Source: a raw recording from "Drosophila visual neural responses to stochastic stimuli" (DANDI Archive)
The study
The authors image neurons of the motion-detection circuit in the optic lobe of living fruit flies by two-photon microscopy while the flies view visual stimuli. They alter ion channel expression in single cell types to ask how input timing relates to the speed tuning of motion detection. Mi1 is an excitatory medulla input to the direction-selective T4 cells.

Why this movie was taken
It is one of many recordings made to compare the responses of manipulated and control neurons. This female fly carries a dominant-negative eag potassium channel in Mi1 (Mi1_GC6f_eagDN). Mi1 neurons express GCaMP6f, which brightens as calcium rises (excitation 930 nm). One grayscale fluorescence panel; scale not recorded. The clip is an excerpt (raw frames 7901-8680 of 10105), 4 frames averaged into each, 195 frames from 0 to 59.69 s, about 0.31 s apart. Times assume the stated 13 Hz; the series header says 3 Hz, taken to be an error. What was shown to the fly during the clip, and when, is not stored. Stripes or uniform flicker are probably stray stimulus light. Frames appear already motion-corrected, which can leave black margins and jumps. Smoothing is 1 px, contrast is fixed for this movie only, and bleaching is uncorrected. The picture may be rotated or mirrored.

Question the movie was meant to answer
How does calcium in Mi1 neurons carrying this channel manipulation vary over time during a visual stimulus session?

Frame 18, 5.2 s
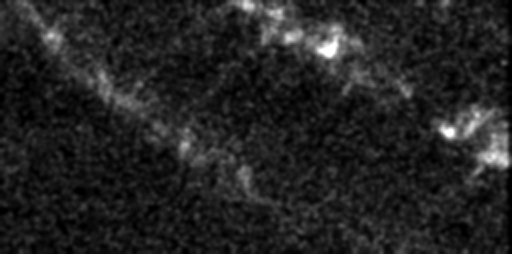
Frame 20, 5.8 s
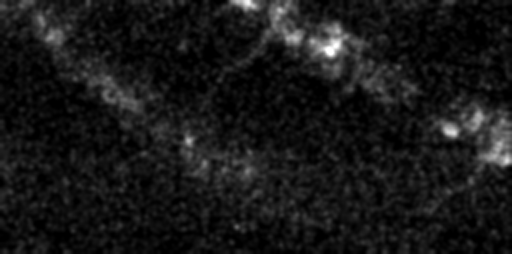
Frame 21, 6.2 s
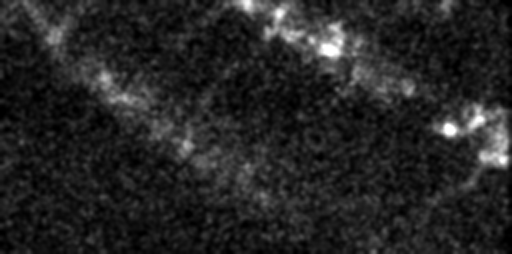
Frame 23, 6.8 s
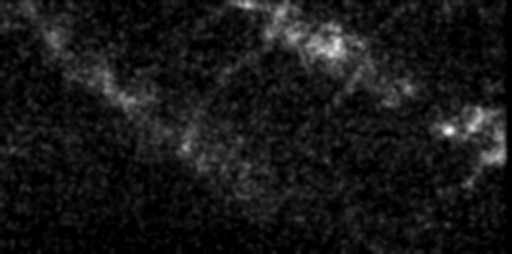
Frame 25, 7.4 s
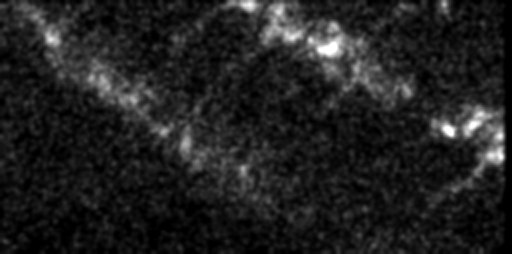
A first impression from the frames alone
Mi1 mean calcium seems to report whether the light fluctuates, not how bright it is on average. Seen: all arbors alternate between low and high signal with a cycle near 10 s. Fine stray-light stripes fill the low phases and vanish in the high phases. The earlier notes measured only a slightly higher but much more variable stray-light mean in the high phases, sometimes below the steady level. Known: Mi1 responds to brightening and partly adapts to steady light. Inference: a rectifying ON cell turns light variance into raised mean calcium, so its low state is a lit but unchanging scene. Alternatives are a pattern favouring these columns, or a difference in light reaching the eye that stray light does not represent.

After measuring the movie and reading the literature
Flickering light doubles Mi1 calcium in one fly
In one of two flies whose cells visibly followed the light, calcium in Mi1 motion-circuit neurons doubled when the light fluctuated instead of staying steady, with average stray light almost unchanged; the other fly mostly did the reverse, so this is not shown to be a rule for these cells.

The mechanism proposed for this finding could not be tested properly, and the tests I could run did not support it. There is no stimulus log or graded-variance stimulus, and the one control movie shows no light response. Within fluctuating blocks, Mi1 calcium did not rise with light variability in any of six movies, and this fly's two recordings show no rectification at 0.31 s. The other light-following fly mostly shows the opposite sign.

The observation itself is solid. Mi1 cells feed brightness increases into the ON motion pathway. Here their calcium switches level every five seconds. Blocks defined only from stripes in dark tissue have a 10.00-s cycle, half steady, half fluctuating. Arbor signal above dark tissue is 262 in fluctuating blocks and 128 in steady ones, separated in all epochs; dark tissue changes from 55.1 to 57.8 while its variability triples. All 88 arbor patches rise. A second recording of the same fly repeats it (x1.93, 82 of 82 patches). Brightness alone does not explain it: when the preceding 1.5 s of light averaged below steady, calcium was still x2.17 and x2.20, and a linear light filter fails. Against this, epoch means of calcium and light do correlate (r 0.65, 0.85).

The effect is seen in one of two light-following flies. Fly 2658 follows light strongly (cross-validated r 0.70), yet its mean falls to x0.67, with 59 patches falling and 21 rising, both positively correlated with stray light. Three further movies show neither a block effect nor light-following, so they decide nothing. No claim about eagDN or Mi1 in general follows.

A rectifying ON response to fast fluctuations remains the likeliest cause (about 0.45), because averaging four frames could hide the fast signal; local pattern is close behind (about 0.35).

Could the data handling produce it? A single imaging plane cannot exclude stimulus-locked axial movement. Motion correction leaves shifts below 0.6 px. Averaging hides fast events but cannot create a twofold level change; clipping of dark pixels is about 4% and the dark-tissue median gives the same 1.05 ratio. The excerpt covers six cycles of a longer session, and whether the effect lasts is unknown.

The nearest paper opened, PMC13211874, gives Mi1's ON flash plateau and noise receptive field, not this comparison. The source paper and Matulis et al. 2020 were unavailable and may contain it. Left as new: the x2 shift in one fly and its reversal in another. The first reader's title is too general.

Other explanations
1) Local pattern or column position: the fluctuating pattern, or the steady field, was locally more or less favourable for these columns, while stray light averages the screen. For: in 2658, falling (59) and rising (21) patches both correlate positively with stray light (median 0.54, 0.49); no grading with variance. Against: 88 of 88 and 82 of 82 patches rise in this fly's two recordings. About 0.35.
2) Fluctuating blocks simply brighter. For: ratios 1.05 and 1.04, and epoch means of calcium and light correlate (r 0.65, 0.85). Against: x2 persists at or below steady light (3 of 12 fluctuating epochs at x1.71-1.90); linear filter fails; four recordings of other flies with the same blocks give 0.96-1.02. About 0.05.
3) Behavioural state, network inhibition or another baseline shift locked to blocks. For: slow approach to plateau; reversal in 2658. No behaviour recorded. About 0.1.
4) Artefact: stray light in the ROI, bleaching or axial movement. Against: arbor rise of 134 units vs 2.7 in dark tissue, small x-y shifts, reversal in another fly. Stimulus-locked axial movement is not excluded. About 0.05.
5) An effect of eagDN: not testable; the one control movie shows no light response.

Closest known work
Nearest opened: PMC13211874. GCaMP6f in Mi1; full-field ON flash gives a transient then a sustained plateau, returning to baseline at offset; noise bars give a fast ON, slow OFF subfield. Same: cell, indicator, ON polarity. Differs: in the passages read, no comparison of mean calcium in steady and fluctuating light. Left as new: only the x2 steady-to-fluctuating shift in 1 fly and the opposite shift in another.
PMC8967382 (opened): states that Mi1 shows almost instantaneous, strong contrast adaptation, citing Matulis et al. 2020. Differs: second-hand, about adaptation to contrast, not mean calcium.
Matulis et al. 2020, PMC7003801 (tried, not open): likeliest place for the same comparison; unread, so it may already contain this.
PMC8891015 (opened): Mi1 voltage positively correlated with luminance in 60 Hz white noise. Differs: voltage and receptive fields.
PMC8371135 (opened): rectifying voltage-to-calcium step, in T5. Differs: another cell type.
PMC11450186 (opened): luminance gain control in transmedullary neurons. Differs: mean luminance, not variance.
PMC10752861 (opened): a normalization model; no Mi1 result in the passages read.
PMC5606228, PMC5776785 tried, not open.

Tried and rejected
Linear light drive over 5 s (R2 0.17 vs 0.71 for phase). Frozen repeated stimulus (stray-light waveform correlation across epochs 0.01). x-y drift, saturation. Plateau adaptation: -0.039±0.021 and -0.035±0.025 /s, not convincing. Graded variance as driver within blocks: no correlation above null in any of 6 movies for sub-frame SD or frame SD. Visible rectification at 0.31 s: not found in this fly. Rec 3154 gave a steeper slope above steady light (CI 2.34 to 9.14), but its cross-validated light-following is absent, so I give it no weight. Control and sloRNAi movies as negative controls: rejected, no light-following.

